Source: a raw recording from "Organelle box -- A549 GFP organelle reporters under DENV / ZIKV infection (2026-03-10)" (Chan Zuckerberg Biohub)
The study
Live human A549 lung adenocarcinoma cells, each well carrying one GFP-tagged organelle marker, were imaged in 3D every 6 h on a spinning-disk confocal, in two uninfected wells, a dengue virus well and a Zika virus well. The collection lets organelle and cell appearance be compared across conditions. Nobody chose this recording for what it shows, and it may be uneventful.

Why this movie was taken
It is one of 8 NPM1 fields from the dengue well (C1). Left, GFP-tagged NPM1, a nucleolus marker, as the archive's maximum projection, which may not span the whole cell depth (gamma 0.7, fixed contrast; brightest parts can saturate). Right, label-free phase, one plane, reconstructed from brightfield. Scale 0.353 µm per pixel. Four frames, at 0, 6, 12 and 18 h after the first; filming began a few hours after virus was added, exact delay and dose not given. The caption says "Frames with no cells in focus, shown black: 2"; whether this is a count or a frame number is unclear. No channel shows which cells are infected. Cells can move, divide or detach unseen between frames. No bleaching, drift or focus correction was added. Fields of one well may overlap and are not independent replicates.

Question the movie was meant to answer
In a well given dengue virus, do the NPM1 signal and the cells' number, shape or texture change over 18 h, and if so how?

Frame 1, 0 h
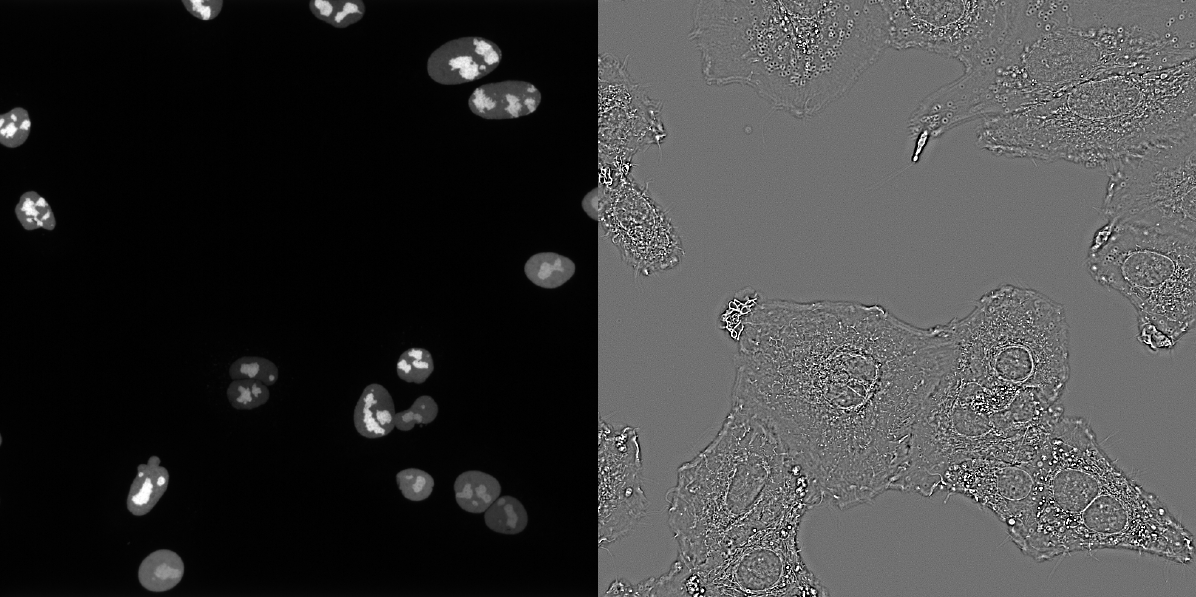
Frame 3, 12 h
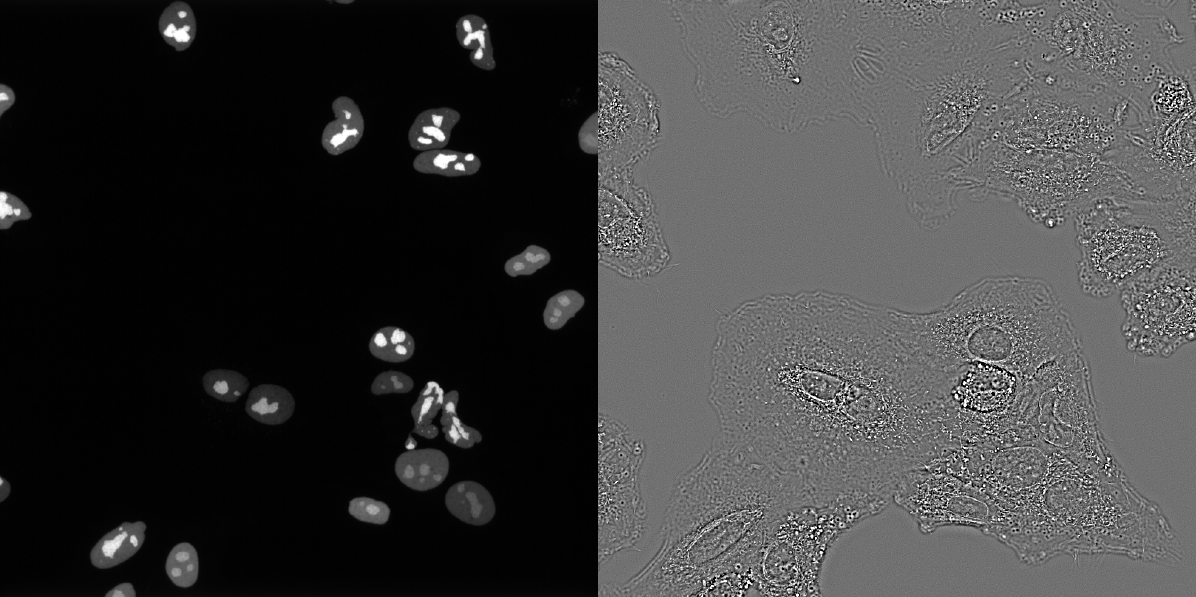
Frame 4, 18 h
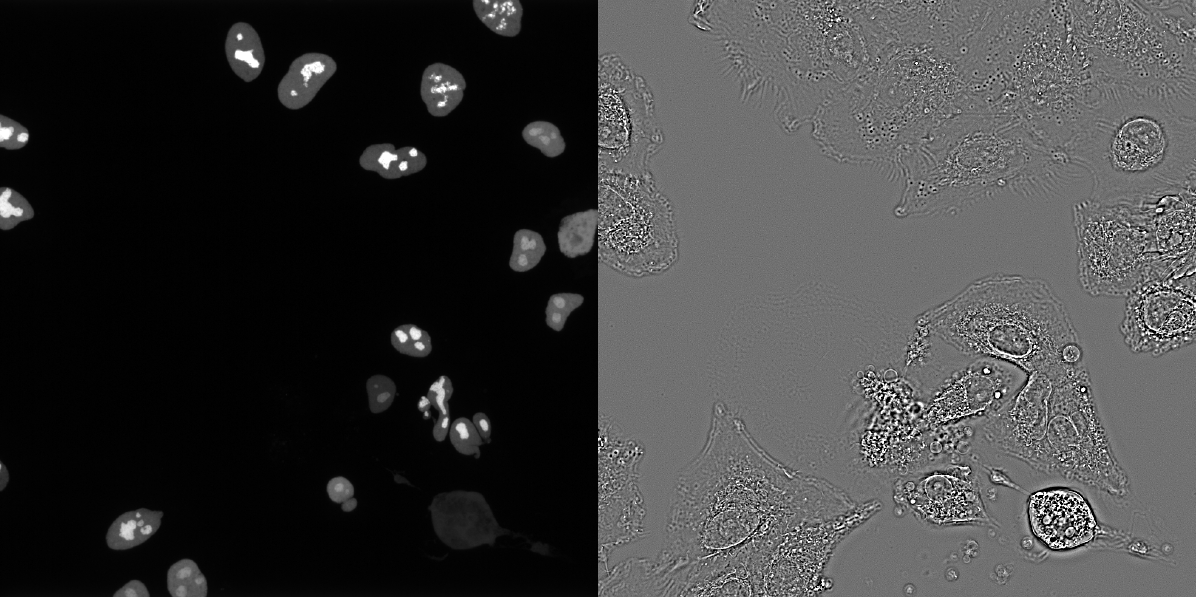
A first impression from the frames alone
The cells that collapse, round up or lose nucleoli all come from the low NPM1-GFP class. Seen: every cell that has collapsed, rounded, contracted or lost nucleoli by 18 h had, at 12 h or in its surviving nucleus, a dim or weakly enriched NPM1 signal. None of the cells with very bright nucleoli rounded or vanished; their only change is fragmented or ragged nucleoli. Inference: NPM1-GFP level or state may mark a subpopulation that is more fragile, more often mitotic, or more permissive to virus. Alternatives: the dim cells are clonal neighbours sharing one stressful location, or this is a post hoc pattern from about five events. Counterexamples exist: the two right-hand daughter-like cells, the dim cells at the lower edge and the re-spread granular cell are dim and remain spread. The binucleate cell is dim but keeps reasonable nucleolar contrast, so total signal and enrichment should be scored separately.

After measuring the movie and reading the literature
Dimmer nucleolus cells failed here, but not elsewhere
In one dengue-well field none of 11 cells with bright nucleoli had visibly failed by 18 h while about three cells without the brightest nucleoli had, but those three were not one kind of cell, and over the same interval in five other fields weak-nucleolus cells were not lost more often.

What cannot be tested comes first: no channel shows infection, death or lineage, and the 6 h frame is blank, so cause is untested and only 12 to 18 h can be scored.

The first reader saw that cells failing by 18 h were never those with brilliant nucleoli. In this field that is roughly true: 0 of 11 high-contrast nuclei failed, against 3 of 9 to 5 of 11 other cells. But three kinds of nucleus were merged. The binucleate cell that disintegrated was dim yet strongly enriched (ratios 7.7 and 6.9). The two nuclei replaced by a rounded cell were dim and weakly enriched (2.2, 2.1). The contracted cell with a bud was weakly enriched but not dim. The right-edge and upper round cells have no secure 12 h identity. Depending on counting, p runs from 0.014 to 0.07; by enrichment alone, from 0.13 to 0.53. All is post hoc, and the three firm events share one island.

In the other movies nuclei form two groups by nucleolus-to-nucleoplasm ratio, about 2.2 and 5.5. Mean GFP barely differs between them; the weak group carries more in the nucleoplasm. It is present at the first frame and in the uninfected field. That these are reporter sublines is inference.

The missing test was then run. From 12 to 18 h in five other fields, 0 of 30 weak-group and 3 of 58 strong-group interior nuclei were unmatched (p = 0.55). One strong-group loss is firm: in DENV_2 one of two bright nuclei is replaced by a compact rounded dim cell while weak neighbours stay. The other two may have moved out of view. Very dim nuclei persisted in 5 of 5 cases, only two of them in dengue fields.

Measurements against my reading: DENV_2 also holds a blebbed cell with a weak-ratio nucleus and a dim round body whose predecessors are unknown; these could be weak-group failures. Two weak-group links there are long. The weak group is scarcer in the one uninfected field (20% v 38%), from repeated nuclei in single wells.

Dim diffuse GFP in a rounded cell may be a result of the event: dividing cells in three other fields show it and re-form nucleoli, in line with known mitotic NPM1/B23 behaviour. Maximum projection adds uncertainty to any brightness loss.

The record has no paper. The nearest paper opened links Zika infection to lower NPM1 and apoptosis, as a consequence and not a predictor.

Verdict: a partly correct local description of about three cells; the class does not hold together and the fragility or permissiveness reading is not supported. A modest effect is not excluded.

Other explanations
1. Local or clonal clustering in one island (about 50%, compatible with the best explanation). For: all 3 firm events share the lower island. Against: three high-class nuclei there (12, 15, 17 at 12 h) stayed attached.
2. Mitosis rather than death for the one rounded cell (about 35%). For: diffuse cytoplasmic NPM1-GFP accompanies division in 3 other fields; parents were seen as high-ratio (4.8, 4.8) in DENV_15 and the uninfected field, while in ZIKV_6 the class is known only from daughters. Against: coarse granular phase, tails, debris.
3. Truly dim cells are more fragile (about 6%). For: 4 of 5 dim interior nuclei lost here. Against: 2-3 cells; 5 of 5 persisted elsewhere.
4. Weak enrichment marks fragility, infection or permissiveness (about 4%). Against: 0 of 30 lost elsewhere; present at the start and in uninfected cells. For: two uncertain low-type failures in DENV_2.
5. Nucleolar NPM1 release before death (about 8% for individual cells). Against: the binucleate cell was strongly enriched 6 h earlier.
6. Display or imaging artefact. Gamma and saturation did not create the two groups, since saturation only understates high ratios. Maximum projection can lower apparent GFP in a round cell and cannot give protein totals; a limited projection depth could dim a cell out of range. DENV_15 and DENV_2 are globally dimmer at 6 h, so brightness is not comparable across frames. The lost 6 h frame hides paths and predecessors.

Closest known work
PMC5709411 (opened, passages; nearest): Zika virus in neural progenitors and neurons; reduced NPM1 intensity in infected cells, with capsid linked to ribosomal stress and apoptosis. Same: flavivirus, NPM1, cell death. Differs: fixed cells with a viral marker, NPM1 loss is a result of infection, not a predictor; other virus and cells. What would be left as new is prediction of fate from earlier NPM1-GFP, which is not supported here.
PMC5133708 (opened, passages): live EGFP-NPM1 moves from nucleoli to nucleoplasm within minutes of stress. Differs: acute and induced, not two stable groups, no fate link.
PMC4032110 (opened, passages): NPM1/B23 joins the chromosome periphery when the nucleolus disassembles in mitosis. Relevant to ordinary nucleolar loss; no virus.
PMC9640912 and PMC11347172 (openings in search results only): single-cell dengue reporter imaging; nucleolus-nucleoplasm shuttling assay. Neither opening reports the claimed link.

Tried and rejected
Linking all three intervals for pooled loss rates: rejected, because division and merged nuclei count as losses; kept only for 12 to 18 h, with long links listed. Two low-ratio links in DENV_2 are long (84 and 88 px) and could hide a loss; a swap of each for a loss would give 2 of 30 v 3 of 58, still no excess of note.
Seven hand-picked rounding, dividing or dying events (2 low, P = 0.51): dropped as evidence, because only one was clearly not a division or reversible and some classes were known only from daughters.
Low-group share by condition (38% dengue, 20% uninfected, 40% Zika): the difference runs in the direction of a virus effect, but nuclei are repeated, one uninfected field and one well each were used, and the low group is already present at the first frame; not a test.
GFP sums as a conserved quantity (720 to 149 for the rounded cell): rejected because of maximum projection and an included neighbour.

